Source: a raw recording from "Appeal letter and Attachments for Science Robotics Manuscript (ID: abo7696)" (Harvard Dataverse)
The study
The authors examine underwater adhesion and sliding of the rock-climbing fish Beaufortia kweichowensis, which uses its body as a suction cup.

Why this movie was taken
It accompanies an appeal and response to reviewers, and concerns where round structures seen in the skin lie. It shows skin, probably at the ventral suction cup (inferred), thought to be living; mounting and anaesthesia are unknown. No treatment, stimulus or marker is recorded. Grey is transmitted light (Nikon Ti2, 20x; contrast mode unknown), about 0.57 µm per pixel, field about 262 x 410 µm. The focus moves deeper during the movie: about 41 µm of focus-drive travel from the position labelled as the fish's surface at frame 1 (interpolated), 48 at frame 76, 54 at frame 201, 58 at frame 326, 67 at frame 451 and 90 at frame 600. Depth and time change together, so sharpening, blurring, appearing or vanishing may reflect depth alone. The 600 frames (25 per second, 20.0 to 44.0 s of a 50.7 s screen recording) include only about 300 distinct ones; real-time playback is inferred. The compressed video was cropped and made greyscale; illumination is uneven, with near-saturated patches.

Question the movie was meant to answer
Do the round structures lie on the skin surface or under the epidermis?

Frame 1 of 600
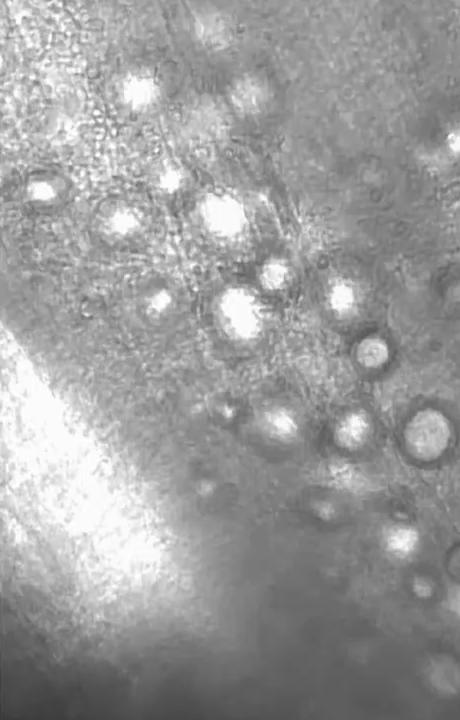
This is living skin, probably from the ventral suction cup of a hillstream loach, a fish that holds onto rock by sealing its body margin against it. In fishes generally, a living, mucus-coated, multilayered epidermis containing secretory cells lies over a collagenous dermis with capillaries, nerves and pigment cells, and fat may lie deeper. The location of the round bodies matters because both answers have been proposed in this species: gas microbubbles of about 50 µm trapped under the ventral skin as a seal (PMC5110960), and dense transparent vesicles where the belly meets the paired fins (PMC10408705). The downward focus sweep tests this.

Already about 41 µm below the labelled surface, the tissue holds many separate round bodies, roughly 10–35 µm across. Two have crisp dark rims and smooth interiors, so they lie near focus. Others concentrate light into blurred, saturated centres, as refractile spheres do away from focus, so the bodies probably sit at several depths or in tilted skin. Lipid-filled cells or droplets would fit, but large secretory cells remain possible. Between them lies a mosaic of granules or small cells, about 5 µm each, crossed by fine paired lines that may be capillary walls or fibres. One frame cannot show blood flow, or whether the epidermis has been passed.

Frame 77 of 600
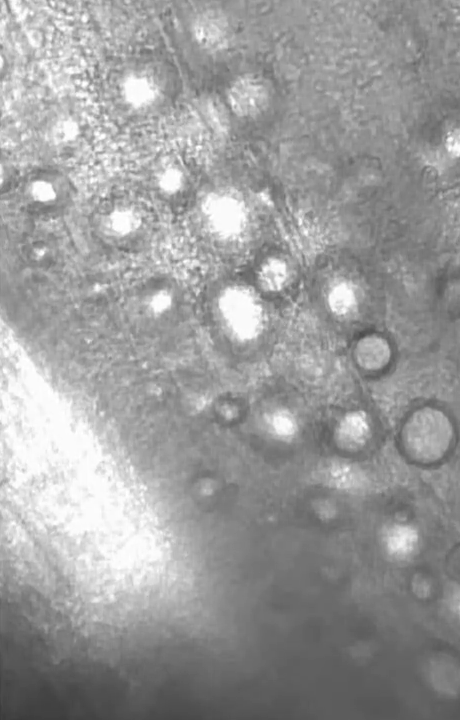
The round bodies hold fixed positions relative to one another as the focus goes about 7 µm deeper in roughly 3 s, so they appear embedded rather than drifting in surface mucus. The two sharp-rimmed bodies show slightly wider interiors and thinner dark rims, the larger interior going from about 26 to 28 µm while its outer edge stays near 33 µm. Growth that fast is implausible; the focal plane is probably nearing their equators, although defocus also alters apparent width. Several smaller bodies now become distinct, including one ringed body near the bright tissue edge, which supports bodies centred at different depths.

Meanwhile the mosaic of small cells or granules softens slightly toward the bright edge, stays crisp among the central bodies, and begins to emerge on the side away from that edge, where it was blurred. The cell layer therefore probably slopes, lying deeper away from the edge. Straight paired lines and a short rod-like element sharpen between the bodies, so near the edge the focus may be entering fibrous or vascular tissue, perhaps dermis, with many bodies centred at or below this transition. That favours a buried location, but no basement membrane is identifiable, and I see no convincing blood flow.

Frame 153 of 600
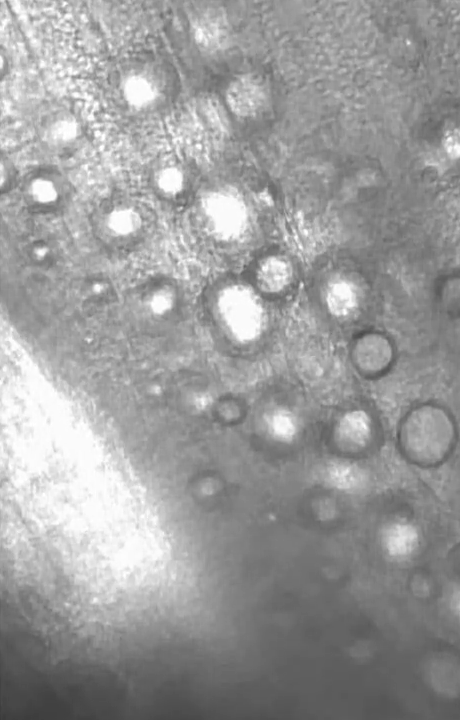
The round bodies stay fixed in the tissue, with no drift, merging or discharge visible. Their appearance changes progressively through these 3 s, as expected from a focus that keeps descending nominally about 3 µm; many bodies change together, so simultaneous swelling or secretion is much less likely.

Bodies toward the bright tissue edge gain dark rims around their bright centres, and the small ringed one there becomes an even, thin-walled disc. A disc at the opposite margin also gains an outline, while the largest disc's rim thins with little change in width. Their centres therefore span several depths, many at or below this plane. Smooth, sharply bounded interiors still fit lipid, but do not exclude secretory cells.

Among the central bodies the granular mosaic gives way to parallel, fibre-like bands, while on the side away from the bright edge the mosaic becomes sharper. A tilted layer of small cells lying over fibrous tissue would do this, as epidermis lies over dermis, although cells and fibres may also intermingle. The epidermal boundary remains unidentified.

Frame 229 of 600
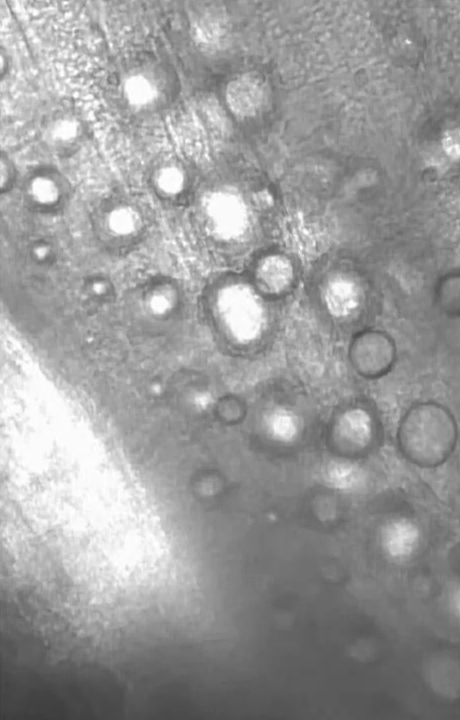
The round bodies remain fixed and intact as focus descends another 3 µm or so, which fits stationary inclusions in the tissue; none visibly moves, bursts or discharges. Most of the change comes within the first second or so and affects many bodies together, so depth explains it better than physiology. Several smaller bodies near the bright tissue edge gain tighter bright centres and clearer dark rims, while the two sharp discs keep their widths but their rims thin. The largest is about 34 µm across.

Among the central bodies the granular mosaic softens further while parallel, fibre-like striations remain, probably collagen bundles or other dermal fibres. On the side away from the bright edge, the mosaic that sharpened late is now crossed by fine lines, so the same succession, small cells first and fibres next, seems to follow there at a greater depth. The mosaic persists in other places. If the bodies refract more strongly than their surroundings, as lipid would, and light enters from the fish's far side, the bright-centred ones should still lie deeper than this plane. This strengthens the case for burial beneath the surface, and is compatible with fat cells, but neither the epidermal boundary nor the contents are identified.

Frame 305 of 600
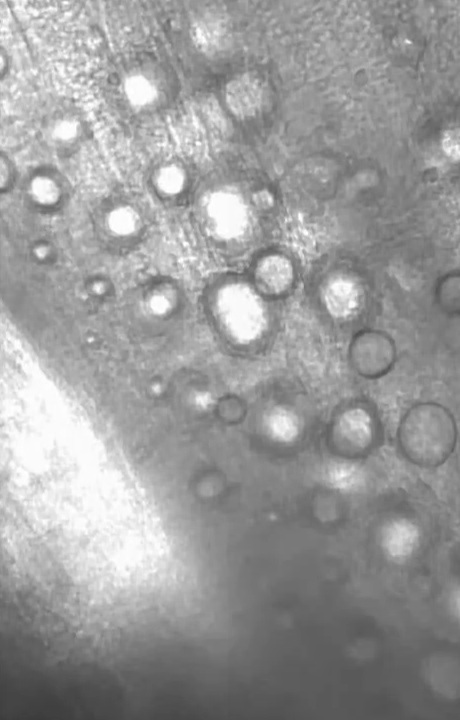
The skin barely changes over these 3 s: the round bodies keep their positions, sizes and outlines, and the striated bands between them stay put. Focus is nominally about 2 µm deeper, a small step compared with bodies 10–30 µm across. At most, a few faint bodies on the side away from the bright tissue edge show slightly clearer outlines, as more deeply centred bodies would.

This near-still view tests for blood flow, and no cells visibly travel along the paired lines. That weakens my early suggestion of capillaries and leaves fibres more likely, although stopped circulation or vessels out of focus could look the same.

The largest bright-centred body and its smaller, ringed neighbour appear to touch without merging. Separate fat cells, each with its own membrane, would behave this way, but so would secretory cells, or bodies overlapping at different depths. The epidermal boundary is still not visible.

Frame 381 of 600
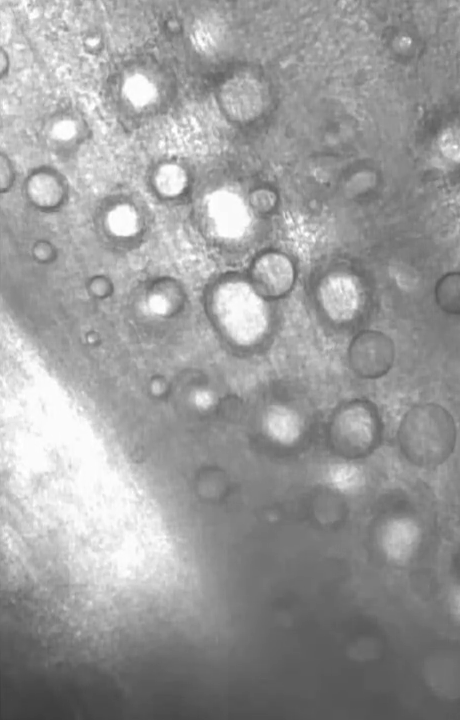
The round bodies stay fixed and intact while focus goes roughly 4–5 µm deeper, and the order in which they sharpen gives their depths. Several small bodies beside the bright tissue edge, about 8–15 µm across, lose their bright points and become evenly filled, thin-walled discs, as does a larger one nearby. This supports my earlier inference that bright-centred bodies lie deeper than the focal plane. The largest disc and the small ringed one fade instead, so focus has probably passed their equators. Such strong, smooth refraction fits lipid, though no stain confirms it.

The striated bands soften just as these bodies resolve, so many bodies appear centred below the striations. If those are dermal collagen, the bodies would be deep dermal or subdermal fat cells, perhaps soft padding or an energy store, rather than surface structures. Several large bodies remain bright-centred and are probably deeper still. The epidermal boundary is still unseen.

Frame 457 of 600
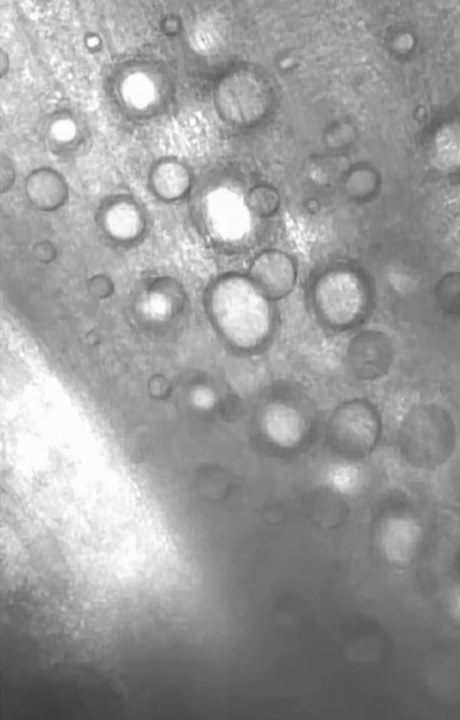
The round bodies stay fixed and intact as focus goes about 6 µm deeper, and a new set comes into view, so the population extends deep into the tissue rather than forming one superficial layer. Farther from the bright tissue edge, several outlines emerge that were faint or absent, while the small discs beside that edge dim and fade. Bodies thus seem centred at shallower levels near the edge, though large ones still focus light from deeper everywhere. Bright before focus and dim after it is how convergent, lipid-like spheres behave.

Fine parallel lines persist or sharpen between the bodies, and show through some discs, including one about 35 µm wide. That corrects my suggestion that the bodies lie mostly below the striations: they probably sit among fibres, with fibres above or below them. Fat cells held in collagen-rich connective tissue would fit and might make a compliant cushion, but neither identity nor the epidermal boundary is established.

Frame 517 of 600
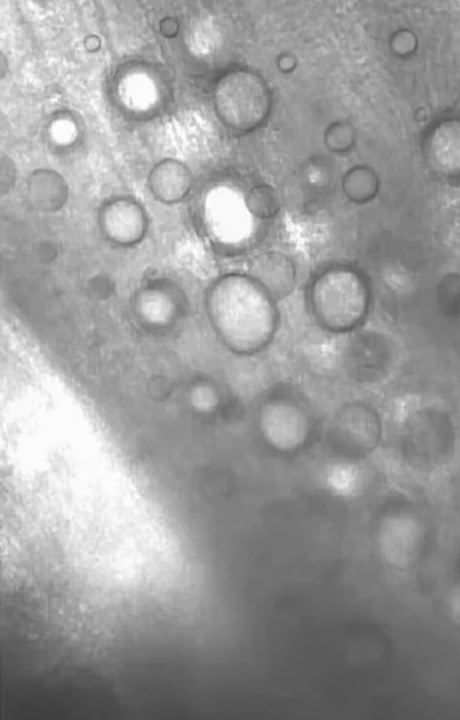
The round bodies form a stack several tens of micrometres thick, and none visibly moves, merges or empties as focus descends nominally another 9–10 µm. Small bodies far from the bright tissue edge change from bright points to thin rings, while those beside that edge dim to faint discs, extending the same depth order. Several large bodies still concentrate light, so their centres probably lie deeper than about 77 µm.

The large oval body, about 40 by 45 µm and bigger than the maximum I gave earlier, stays sharp while its smaller, thin-walled neighbour fades. I described those two as appearing to touch; because one leaves focus well before the other, they more likely overlap at different depths. A second small body, beside the brightest one, behaves alike: its ring fades across the edge of its still-saturated neighbour, so it too probably lies shallower.

Such a range of sizes would fit fat cells holding different amounts of lipid. A thick, buried layer could probably cushion or store energy, but could not touch the rock. The epidermal boundary itself is still not visible.

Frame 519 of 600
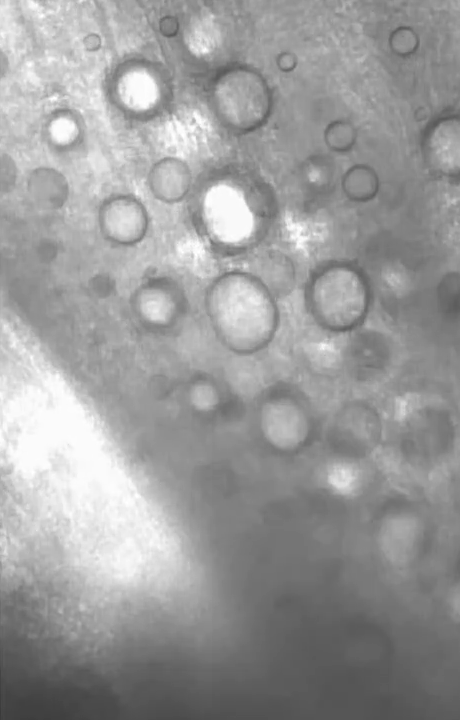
The round bodies stay intact and hold their arrangement over these 0.08 s, and several change together in a way that fits one focus step rather than cell activity. The small ringed body beside the brightest one loses its outline and becomes a vague grey patch within its neighbour's dark margin. This could pass for fusion, but the neighbour's saturated core neither grows nor changes shape appreciably, and the thin disc overlapping the large oval body fades at the same moment. The small body therefore probably lies shallower, partly over its neighbour, as I suggested before.

Farther from the bright tissue edge, a small body loses its bright interior and becomes an evenly filled ring, so its centre is probably close to this plane. One small step thus leaves some bodies and reaches others, as expected if fat cells, or similar inclusions, are scattered through the tissue's thickness. Their contents and the epidermal boundary remain unidentified.

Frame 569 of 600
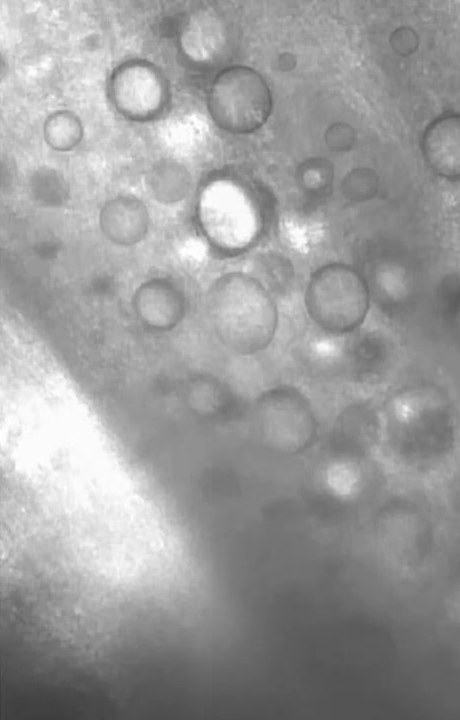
The round bodies remain intact and fixed while focus descends roughly another 8 µm, so they still behave as inclusions held in place, now followed to about 85 µm on the focus drive. The brightest body's core widens modestly, from about 26 by 36 to 28 by 40 µm, as its dark margin thins and the notch beside its small neighbour fills in. This is not growth or fusion with that small body, which persists as a dim patch outside the core, and separate bodies change in step, one passing from a bright point to a thin ring of about 22 µm.

The large oval body and the small rings farther from the bright tissue edge fade, while deeper bodies begin to show bright centres, so I see no floor to the layer. Some fine parallel lines blur away, although striations persist elsewhere, as expected if bodies extend below part of the fibrous tissue. Buried fat cells remain the best guess, but larger spheres focus light farther away, so their lingering brightness may exaggerate their depth.

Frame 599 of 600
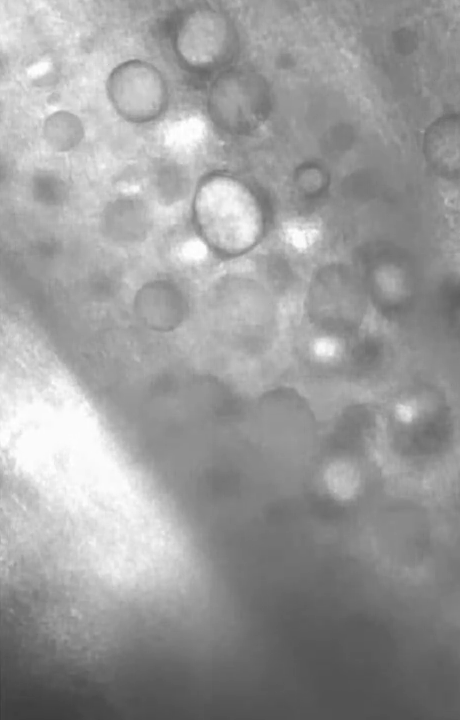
The round bodies stay fixed and intact to the end, and the brightest one finally shows its outline: its saturated core dims and fills a thin dark rim of about 40 by 48 µm. It did not swell, because its outer edge hardly moves; focus is nearing its equator, so it does lie deep, at roughly 90 µm of drive travel. A nearby small body opens from a bright point into a ring of about 18 µm, while the large oval body and several previously sharp discs fade together, gradually, with one larger step about midway. Bright points persist or emerge elsewhere, so the layer probably continues deeper.

Across the sweep, bodies came into focus at successive depths, with no sign of discharge or movement. That argues strongly against a surface location and fits fat cells in connective tissue, perhaps a compliant cushion or energy store. Because the epidermal boundary was never seen, "under the epidermis" remains likely rather than proven; fish epidermis can itself hold large buried cells, such as the club cells of a catfish, which sit in its middle layer (PMC3511466). Lipid needs a stain or sections.

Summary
The skin holds many separate, smooth, refractile bodies, roughly 7–48 µm across, fixed among fine fibre-like bands. Fat cells in connective tissue remain the best guess, and they might cushion the suction cup or store energy. No body visibly moved, merged, burst or discharged in 24 s; the changes fit focus moving through stationary tissue. At 0 s (about 41 µm of drive travel), a mosaic of small cells or granules was sharp toward the bright tissue edge and among the central bodies, two bodies had crisp rims and most others only concentrated light. By 6–9 s the mosaic had given way to striations among the central bodies but had sharpened on the side away from the edge, and more bodies had gained outlines. By 15 s small bodies beside the bright edge had become thin-walled discs, while some earlier ones faded. By 21 s bodies farther from that edge had sharpened, and at 24 s (about 90 µm) the brightest finally showed its rim. The bodies therefore form a deep, staggered population, not a single layer, and its floor was not reached.

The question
The movie answers partly. It argues strongly against a surface location: the bodies come into focus successively over about 50 µm of drive travel, starting 41 µm below the labelled surface, and some overlap at different depths. Frames 1, 229, 381, 519 and 599 show this order. The optics also argue against surface gas bubbles, which have been reported under this fish (PMC5110960): many bodies are bright before focus and dim after it, as converging, lipid-like spheres are if light enters from the fish's far side, and gas should do the reverse. Frames 1, 153 and 229 add that the mosaic gives way to striations, earlier near the bright edge than away from it, and that many bodies resolve after it, as expected if a tilted epidermis lies above them. But the mosaic persists in places, and no basement membrane is visible. This excerpt never shows the surface itself, drive travel is not calibrated tissue depth, and large club cells can lie within the epidermis, as in a catfish (PMC3511466). "Under the epidermis" is likely, not proven.

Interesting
First, the bodies are mostly isolated and vary widely in size, unlike the closely packed, angular cells of trout subcutaneous fat (PMC12456214). They could be fat cells at different filling stages, or epidermal secretory cells (moderate confidence in lipid). A neutral-lipid dye with membrane and nuclear stains would separate these, and feeding or fasting could test whether size tracks lipid stores.

Second, among bodies under about 20 µm, those nearest the bright tissue edge came into focus first, by about 54–62 µm of drive travel against mostly 72–88 µm for those farthest away, and the mosaic shifted the same way. The two large discs that were crisp at the start break this rule: they lie far from the edge yet were shallow. The layer may tilt or follow a fold or skeletal support, perhaps grading the stiffness of the cup (moderate confidence in the tilt, low in function). Confocal stacks with a collagen signal, plus indentation across the edge, would test it.

Third, no blood cells visibly travelled among the bodies, although loach skin is normally rich in capillaries, at least in an air-breathing species (PMC8698756). The tissue could be poorly perfused, circulation could have stopped, or vessels could be out of focus (low confidence). Holding focus while imaging a fluorescent vascular tracer in a fish with a confirmed heartbeat would distinguish these.

